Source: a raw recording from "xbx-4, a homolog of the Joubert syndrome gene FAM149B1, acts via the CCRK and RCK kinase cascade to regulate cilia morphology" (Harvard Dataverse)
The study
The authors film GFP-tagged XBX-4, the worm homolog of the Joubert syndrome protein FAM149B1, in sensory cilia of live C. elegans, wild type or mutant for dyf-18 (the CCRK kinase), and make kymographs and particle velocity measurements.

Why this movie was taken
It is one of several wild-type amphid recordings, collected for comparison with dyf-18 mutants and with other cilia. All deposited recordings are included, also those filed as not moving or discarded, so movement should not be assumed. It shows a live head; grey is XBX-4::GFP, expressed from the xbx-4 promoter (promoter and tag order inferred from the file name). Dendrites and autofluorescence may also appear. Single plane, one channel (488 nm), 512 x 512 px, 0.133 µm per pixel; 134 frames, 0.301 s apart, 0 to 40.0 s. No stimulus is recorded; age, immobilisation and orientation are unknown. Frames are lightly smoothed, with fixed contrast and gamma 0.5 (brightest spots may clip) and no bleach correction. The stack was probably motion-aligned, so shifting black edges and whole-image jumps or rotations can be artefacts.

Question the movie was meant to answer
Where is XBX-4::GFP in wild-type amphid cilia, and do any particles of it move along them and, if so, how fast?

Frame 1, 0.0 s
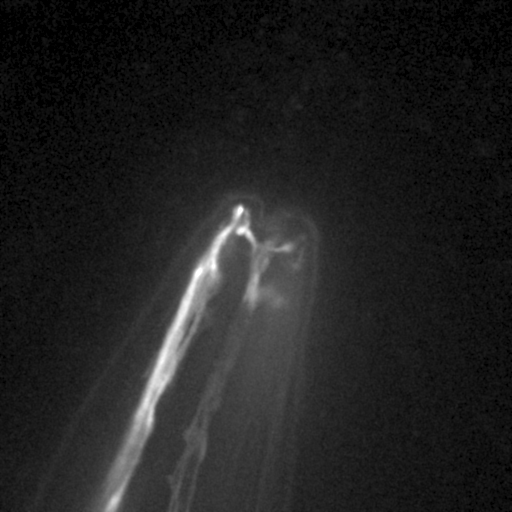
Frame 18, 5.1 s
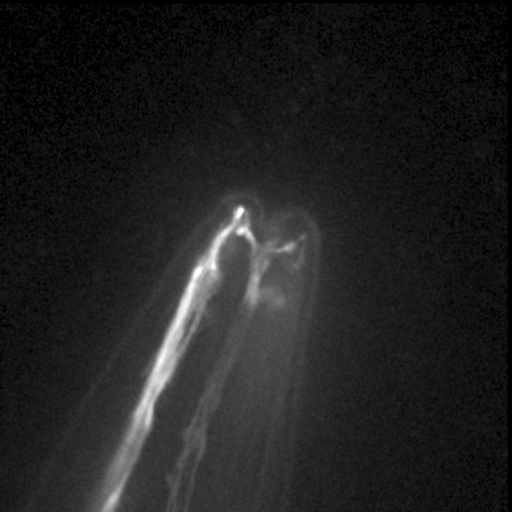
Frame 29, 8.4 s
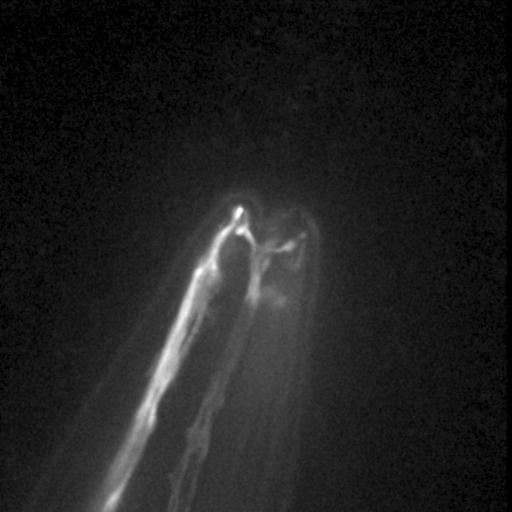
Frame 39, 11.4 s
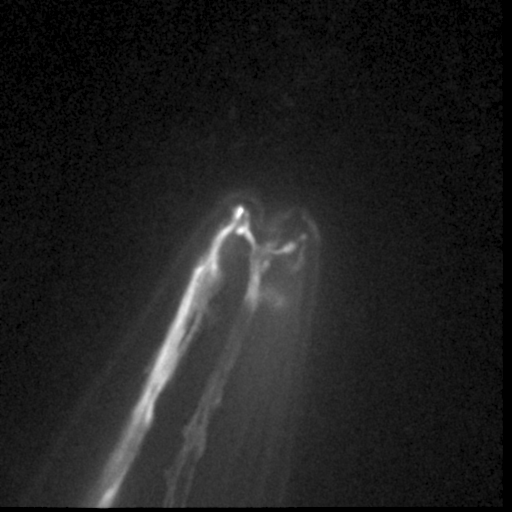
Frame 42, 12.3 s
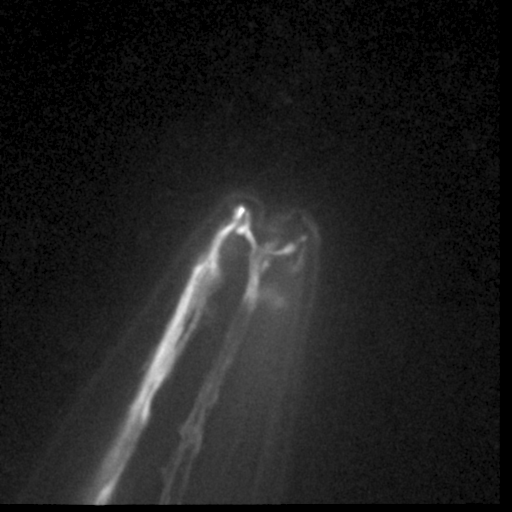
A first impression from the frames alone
A small fraction of XBX-4 probably moves tipward in amphid cilia, above a large pool that does not move. The tip and shoulder spots stay in place throughout. The notes record faint brightenings drifting toward the tip during the first 24 s, at speeds in the range of anterograde IFT and absent from tissue beside the bundle. This speaks directly to the question: XBX-4 could be a sparse or transient IFT passenger rather than a purely static ciliary protein. The contact sheets are too coarse to show the particles, so the claim rests on the kymograph analysis in the notes and remains a population estimate.

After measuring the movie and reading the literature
Faint XBX-4 particles move tipward in amphid cilia
In two recordings that appear to show one live worm, faint packets of the Joubert-linked protein XBX-4 move towards the tips of nose cilia at about 0.7-0.8 micrometres per second, the usual speed of ciliary transport, and a second worm agrees only partly.

Amphid sensory cilia run about 8 um from their bases, the bright 'shoulder', to the nose tip. The first reader suggested that a little XBX-4 moves tipward there over a still pool.

What could not be tested comes first. No IFT marker, kinesin mutant or single-neuron recording is available, so the motor is inferred. The two dyf-18 movies could not be read.

The tipward movement is seen. In frames 1-81 the kymograph shows faint diagonals leaning to the tip. Tipward slopes correlate better than baseward ones, also in the stack as deposited; 40 of 40 analysis variants and 4 of 4 time blocks agree. The speed is 0.7-0.8 um/s. In this movie alone the evidence is modest: p 0.025, and 5 tipward against 2 baseward tracks, or 5 against 4 with the bright tip included. Its dendrites are weakly positive, an automatic map missed the effect, and nothing is detected after the refocusing near frames 85-106.

Recording 137, apparently the same animal, carries the case: 17 tipward and 2 baseward tracks, with parallel streaks plain to the eye, 11 of 12 blocks positive and three dendrite strips near zero. In 132 and 136, apparently one other animal, one path each leans tipward and the other does not. In all, 4 of 6 wild-type cilia paths lean tipward, in two animals at most.

The speed matches middle-segment anterograde IFT of 0.75-0.79 um/s, so ordinary IFT is the likely carrier. Two things do not fit neatly: there is no distal acceleration, and baseward trains of similar contrast, which injected tracks show would be detected, are few. Returning XBX-4, if carried by IFT, must be fainter or more dispersed.

The other half of the claim is not shown. Synthetic particles put the moving contrast near 2-3% of line brightness, but the line contains many overlapping cilia, so this is not a share of molecules. A diffusing pool would also look still.

The finding is not new. The depositors describe these files as XBX-4::GFP movement in amphid, phasmid and AWA cilia with particle velocities. The paper could not be opened, so its numbers and any remark on a still fraction or on direction were not checked. The value is a confirmation: a weak signal noted from stills holds up in the pixels and repeats in a companion recording.

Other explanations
1. Residual motion or registration artefact. FOR: frame jitter ~0.4 px; some dendrite asymmetry in the main movie. AGAINST: same sign in the deposited stack, absent in background, 137 dendrites near zero. ~8%.
2. Focus drift or bleaching moving brightness along tilted cilia. FOR: brightness falls until ~frame 100, then jumps; a very slow shoulder drift. AGAINST: slow change is removed; speeds agree in two recordings; 11 of 12 blocks in 137. ~5%.
3. Chance or choice of path. FOR: p 0.025 in the main movie; streamline map negative; 132a and 136a null. AGAINST: 137 (17 v 2). ~5% for the pair, ~15% for the main movie taken alone.
4. Dendritic traffic overlapping the cilia. FOR: dend2 5 v 2 in the main movie; right arm 16 v 7 in 137, identity unknown. AGAINST: dendrites lie behind the shoulder; 137 dendrite tracks 10 v 13, 7 v 13, 9 v 6. ~2%.
Projection, averaging and excerpting: single plane, one frame per time point; 0.8 px smoothing and gamma are applied equally in all directions and cannot make a slope; strip averaging merges several cilia and can hide, not create, direction. The excerpt (frames 1-81) was set by the first reader and does favour the claim.

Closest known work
Nearest opened paper: PMC3112216. Same: anterograde IFT in C. elegans cilia, XBX-1::YFP and dynein light chains at 0.75-0.79 um/s in middle segments. Differs: other proteins, both directions measured (baseward about 1.1-1.35), and a distal speed-up to 1.19-1.30 not found here.
Nearest overall: Maurya and Sengupta 2021, PMC8692433, not open; only its data record read. Same protein, cilia and recordings; movement and velocities already measured.
PMC9391949 (opened): XBX-4 regulates DYF-18; passages read have no XBX-4 movement. PMC13126320 (opened): xbx-4 behaviour; no transport data in passages read. PMC10281263 (opened): interview, no data. PMC11043347: search opening only.
Left as new: nothing established. A tipward excess without equal baseward tracks is a detail not checked against the paper.

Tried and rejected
Large-crop phase correlation for registration: unused. Automatic streamline map: no ciliary excess in main, small ones in 137 (3-6 um) and in 132 and 136 (6-9 um, 79% positive each); strips are narrow and noisy, so weak evidence against in the main movie. Time-shuffled frames as a null for asymmetry give a smaller spread (0.014) than phase-randomised (0.031), so I quote the stricter one. dyf-18 comparison: not interpretable. Distal speed-up: not found. My first draft said missing return traffic might be low sensitivity; the added baseward injection contradicts this at 3% contrast, and I changed it. Source paper not openable. A check failed and a check printed no numbers; both were rerun.

